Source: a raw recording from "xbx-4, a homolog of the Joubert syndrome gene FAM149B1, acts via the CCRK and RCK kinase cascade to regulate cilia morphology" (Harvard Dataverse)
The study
The authors study XBX-4, the worm homolog of the Joubert syndrome protein FAM149B1, in sensory cilia. They film GFP-tagged XBX-4 in wild type and in mutants of dyf-18, which encodes the CCRK kinase.

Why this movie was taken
It is one wild-type recording from a collection made for kymographs and particle velocities in AWA, amphid and phasmid cilia. All deposited recordings are included, also those filed as not moving or discarded, so movement should not be assumed. It shows the head of a live worm, at the cilia of the AWA olfactory neuron. Grey is XBX-4::GFP from a gpa-4-derived AWA promoter (promoter and tag order inferred from the file name); dendrites and autofluorescence may also appear. Single plane, one channel (488 nm), one full-field panel, 512 x 512 px, 0.133 µm per pixel (about 68 µm wide). 109 frames, 0.302 s apart, 0 to 32.6 s; each is the mean of 3 raw frames 100.7 ms apart, so faster changes are blurred. No stimulus recorded; age, immobilisation and orientation unknown. Smoothed, fixed contrast, gamma 0.58; brightest spots may clip; no bleach correction. Probably motion-aligned by the authors: shifting black edges and whole-image jumps or rotations can be artefacts.

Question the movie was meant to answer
Does XBX-4::GFP signal change position along the AWA cilia over time and, if so, in which direction and how fast?

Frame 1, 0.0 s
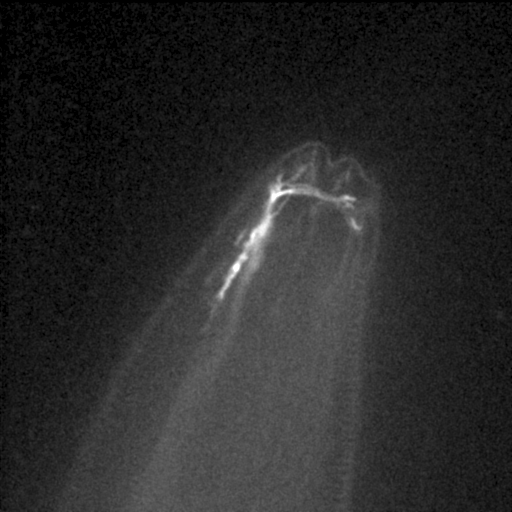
AWA is a paired olfactory neuron that detects odorants such as diacetyl. Its dendrite ends near the nose in a cilium that, unlike the simple rods of many amphid neurons, branches extensively beneath the cuticle, expanding the receptor-bearing membrane. In C. elegans cilia generally, intraflagellar transport (IFT) supplies this compartment: kinesin-2 motors carry trains along microtubules toward the tips and dynein-2 returns them, with kinases including DYF-18/CCRK helping to regulate cilium length and transport. In AWA, moving IFT protein has been seen in the primary stalk and only very rarely in the thin branches (PMC11593760). The experiment asks whether XBX-4, the FAM149B1 homolog, travels along the wild-type cilium or stays put.

At the start, XBX-4::GFP already fills the arbor. A stalk-like stretch of roughly 15 µm runs toward the nose, then fine processes diverge; those crossing the head for about 11 µm already show as two close strands and end in a small fork. The faint continuation behind the stretch is probably dendrite. The ciliary base is uncertain: another study bleached an entire AWA stalk as about 2.5 µm (PMC11593760), so the beaded rear may be swollen periciliary dendrite and the true stalk only the smooth front part around the bend. The beads, one especially strong, could be stable pools, swellings or overlapping processes. The lip outlines and diffuse head signal are probably largely autofluorescence. One frame cannot establish movement.

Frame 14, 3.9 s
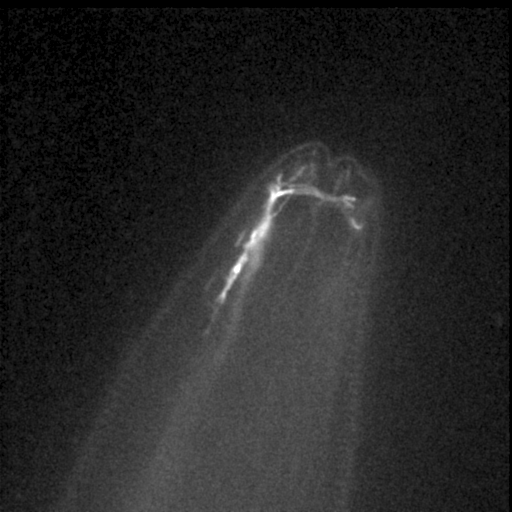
AWA is already sending faint XBX-4 signal forward along the front of the stalk. Over the few micrometres leading into and around the bend at the main branch point, intensity fluctuations of only a few per cent travel toward the branches at about 0.9 µm/s, with no matching return flow. In other C. elegans cilia, anterograde IFT trains commonly move at about 0.5 to 1.3 µm/s, so XBX-4 probably rides with IFT here, though no IFT marker is present to show it.

The strongest accumulation, in the beaded rear half, behaves differently. It keeps its place relative to the stalk's end and the branch point, whereas a carried cluster would have gone roughly 2 to 5 µm. This favours a local swelling, overlapping membrane or a retained pool, possibly one lying behind the ciliary base, though a fixed spot could still exchange molecules. The smaller beads just ahead vary in contrast, and the gaps look more filled in by 3.9 s, but none of them can be followed in one direction. The cross-head branch and its terminal fork persist, as expected of an arbor that is not remodelling on this timescale.

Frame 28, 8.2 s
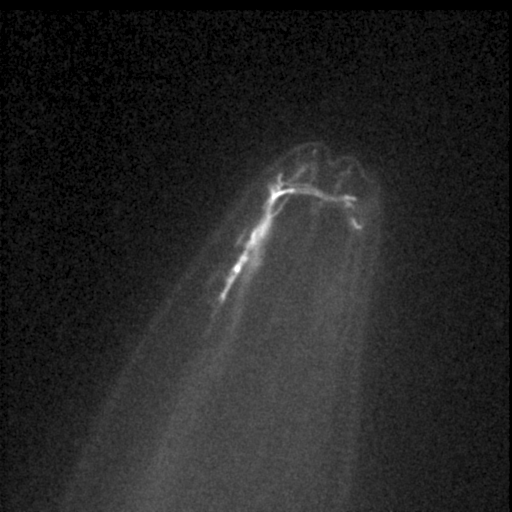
AWA continues to move faint XBX-4 signal outward at the front of the stalk. Through the bend at the main branch point, small fluctuations run toward the branches at about 1.1 µm/s, with no detectable rearward stream. They are only a few per cent of the local brightness, so the moving fraction hides against a much larger standing signal.

Most visible XBX-4 stays in fixed places. The dominant accumulation has now held its position for about 8 s, when a cluster carried at typical IFT speeds would have covered roughly 4 to 10 µm. The second bead, a little under 2 µm toward the nose, stands out somewhat more than at 3.9 s, brightening in place rather than advancing; fluctuating occupancy or a slight focus shift could do this. The terminal fork, hook and presumed dendrite look fainter, but about as much as the body's autofluorescence does, so bleaching is enough to explain it. The branch layout is unchanged.

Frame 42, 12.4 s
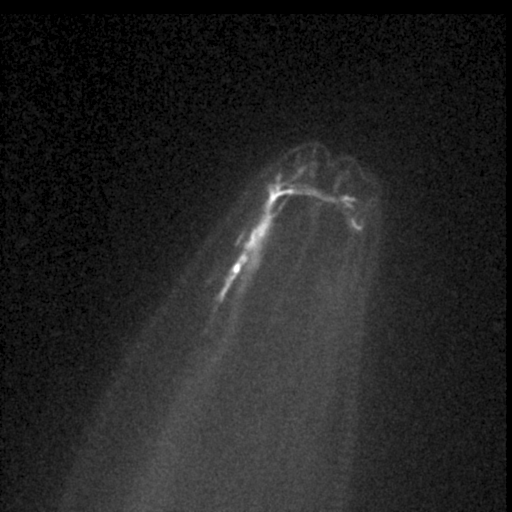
AWA still holds its main XBX-4 pool in place. At 12.4 s the dominant accumulation sits at the same point relative to the branch point and the stalk's rear. Continuous transport at typical IFT speeds would have carried it about 6 to 16 µm, so it is very unlikely to be a single travelling cargo cluster, although its molecules could still be turning over.

The pool looks more prominent, but its brightest part is clipped while everything around it bleaches, so this is not evidence of XBX-4 arriving. The second bead, about 1.7 µm toward the nose, dims along with the rest of the arbor yet stands out from its flanking gaps as well as it did at 8.2 s, so nothing points to transfer from bead to pool. The distal hook also dims at the general rate, while its end looks slightly more curled, probably from focus. The outward stream at the front of the stalk does not rise above noise in these four seconds. Transport may have been sparser, or simply too faint to separate here.

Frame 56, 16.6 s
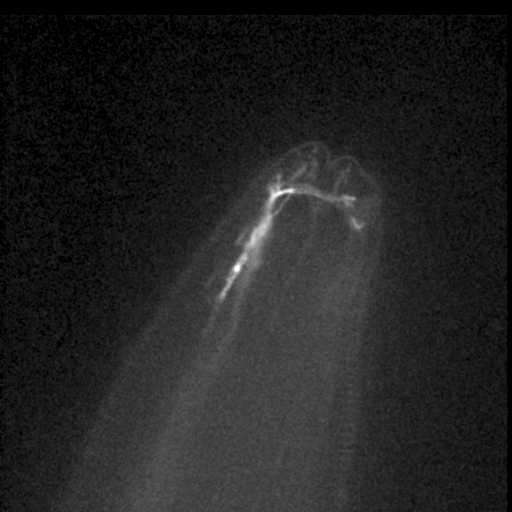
AWA's forward XBX-4 movement is clearest in this interval. Along the front of the stalk and around the bend at the main branch point, brighter and dimmer patches advance toward the branches at about 1.0 µm/s; one dim gap between them travels about 2 µm in under 2 s, starting near 14.8 s. Speed and direction match anterograde kinesin-2 transport known from other C. elegans cilia, and no rearward stream accompanies them. Dynein-2 could still return XBX-4 in smaller or more scattered amounts that blend into the background.

The rear, beaded part shows no such movement. The main pool has not left its site, though a carried cluster could by now have covered about 8 to 22 µm, so XBX-4 there is most likely retained, or concentrated where membrane swells or overlaps. The second bead stays at its site and loses a little contrast by 16.6 s. The terminal fork's upper prong looks simpler, probably from focus rather than arbor remodelling.

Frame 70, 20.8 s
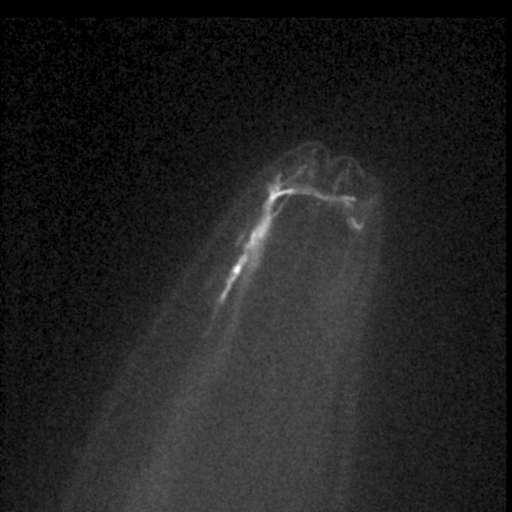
AWA keeps the same division between moving and standing XBX-4. At the front of the stalk, faint fluctuations still run toward the branches, at about 1.3 µm/s and more weakly than in the preceding seconds. Meanwhile the main pool sits at the same distance from the branch point and the rear of the stalk, and the branching pattern persists out to the distal hook. The visible pattern is therefore dominated by protein that is not being carried along as intact clusters, with a thin transported fraction on top.

In the rear stretch, the pool looks slightly less round and the strand behind it more continuous, but no bead leaves the pool or advances into that segment. Slight defocus is the simplest explanation, since the proximal cross-head branch also softens; small particles blending into the background remain possible. The pool's lasting brightness does not establish slow molecular exchange: arrivals and departures could balance, and clipping hides modest changes.

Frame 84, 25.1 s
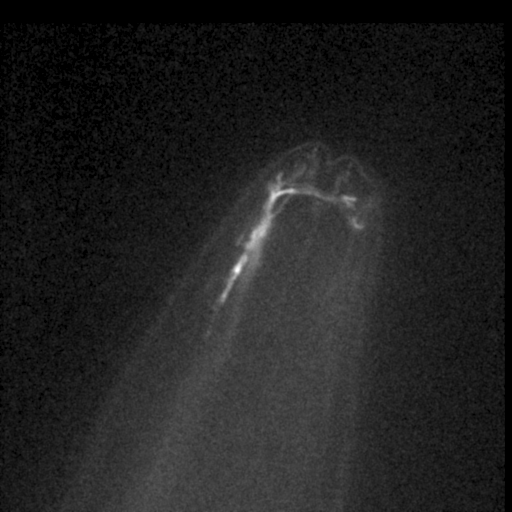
AWA continues carrying faint XBX-4 forward past the main branch point. Through the front of the stalk and the bend, fluctuations travel toward the branches at about 1.3 µm/s over these 4.3 s, again without a detectable return stream. The main pool still stays at its site in the rear stretch and the arbor keeps its layout, so most of the visible protein has not moved in 25 s.

The strand behind the pool now looks smoother, and the bead just noseward merges into a short streak with it as its contrast declines. XBX-4 spreading along the microtubules could do this, but no particle can be seen crossing either segment, and defocus would look the same. At the far end of the cross-head branch, the upper prong appears split again, which supports focus rather than loss of a branch as the reason it looked simpler. The hook and presumed dendrite dim only as much as the whole head does, as expected from bleaching. In AWA, moving IFT protein has very rarely been seen in such thin branches (PMC11593760), and no stream is detectable in them here.

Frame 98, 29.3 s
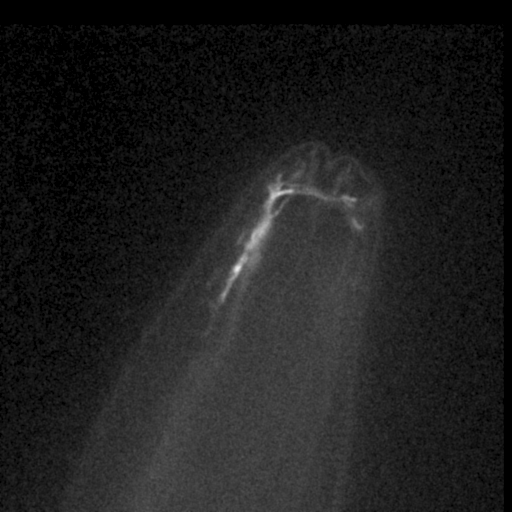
AWA still moves faint XBX-4 outward along the front of the stalk, at about 1.0 µm/s, while its main pool keeps the same site in the rear stretch at 29.3 s. The pool looks weaker and more elongated than at 25.1 s, but no particle emerges on either side. Its brightest part is no longer clipped, so bleaching that has already dimmed the whole head, including tissue autofluorescence, by about a third now shows in the pool too. Slight defocus may add to this; there is no sign of export.

The arbor's architecture is unchanged. The cross-head branch again resolves into two closely spaced strands, as it did at the start, and the fine side strand beside the bend is distinct. Such close running makes overlapping processes a plausible source of some beads, although none is shown to arise that way. The distal hook looks less curled, probably from a shifted focal plane rather than growth.

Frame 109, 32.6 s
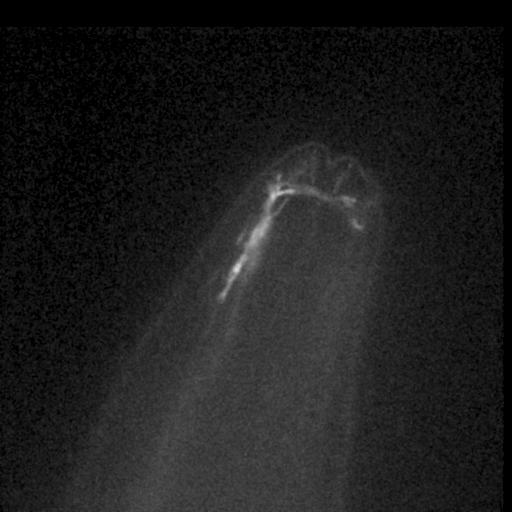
AWA ends the recording still moving a little XBX-4 forward while holding most of it in place. Along the front of the stalk and around the bend, faint fluctuations travel toward the branches at about 1.2 µm/s in the last three seconds, with no detectable return stream. The main pool is where it began, in the rear half of the stalk. Over 32.6 s, continuous transport at typical IFT speeds would cover about 16 to 42 µm, so this pool is held at a fixed site or concentrated by swollen or overlapping membrane, though its molecules could still exchange.

The rear tip of the bright stretch ends in a small compact spot. XBX-4 could be gathering there, but the spot comes and goes, being distinct around 30 s and less so at 31.4 s, with nothing seen travelling to or from it. As the paired cross-head strands blur together, focus is the likelier cause.

This wild-type cell thus shows two populations: a large standing one throughout the arbor, and a small one moving forward in the front stalk, probably with anterograde IFT. Return transport is not detected.

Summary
AWA senses odorants through a branched cilium beneath the nose cuticle. In C. elegans cilia generally, kinesin-2 and dynein-2 carry IFT trains along microtubules, with kinases such as DYF-18/CCRK helping to regulate transport and length.

In this wild-type worm, XBX-4::GFP already fills the visible arbor at 0.0 s: a stalk-like stretch of about 15 µm, paired strands crossing the head and a distal hook. Two populations are present. Most of the protein stands still. The strongest accumulation lies roughly 4.5 µm ahead of the stretch's rear and keeps that position within about 0.1 µm through 32.6 s; a smaller bead, about 1.7 µm further noseward, loses contrast gradually without travelling. A faint fraction moves: in the front of the stalk and around the bend at the main branch point, fluctuations of a few per cent run toward the branches. The arbor keeps its layout. Its signal falls by about 40%, close to the 36% loss of body autofluorescence, so bleaching explains most of the dimming.

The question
Yes, for a small fraction. Along about 5 µm spanning the front stalk and bend, XBX-4 signal moves toward the branches, which is anterograde, at about 1.1 µm/s (roughly 0.9 to 1.4 depending on the stretch measured). The movement stands above noise in every interval except 8.2 to 12.4 s and is clearest from 12.4 to 16.6 s. No retrograde stream is detected. The speed fits IFT in other C. elegans cilia (about 0.5 to 1.3 µm/s), but without an IFT marker the link is probable, not shown. The dominant pattern does not move: the main pool would have covered 16 to 42 µm if carried continuously. The beaded rear and the thin branches show no directed stream; trains as faint as those in the front could escape detection there. Published IFT imaging in AWA likewise finds movement in the primary stalk and very rarely in the thin branches (PMC11593760).

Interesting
1. Movement begins only in the smooth front part, not in the beaded rear. The rear may be swollen periciliary dendrite, with the ciliary base just behind the bend; another study bleached an entire AWA stalk as about 2.5 µm (PMC11593760). I am moderately confident. A transition-zone marker would settle it.

2. Forward movement is seen without return. XBX-4 could come back in smaller or scattered amounts, or diffuse. My confidence that retrograde transport is truly absent is low, because bright standing signal hides weak particles. Photobleaching the stalk and watching it refill from either end, with a second-colour IFT marker, would test it.

3. The distal hook looks partly separated from the cross-head branch, most clearly at 8.2 and 16.6 s. It could be a continuation passing out of focus, or part of the partner AWA's arbor, since the neuron is paired. I am confident of the gap but unsure of ownership. Three-dimensional imaging of worms with only one AWA labelled would decide.

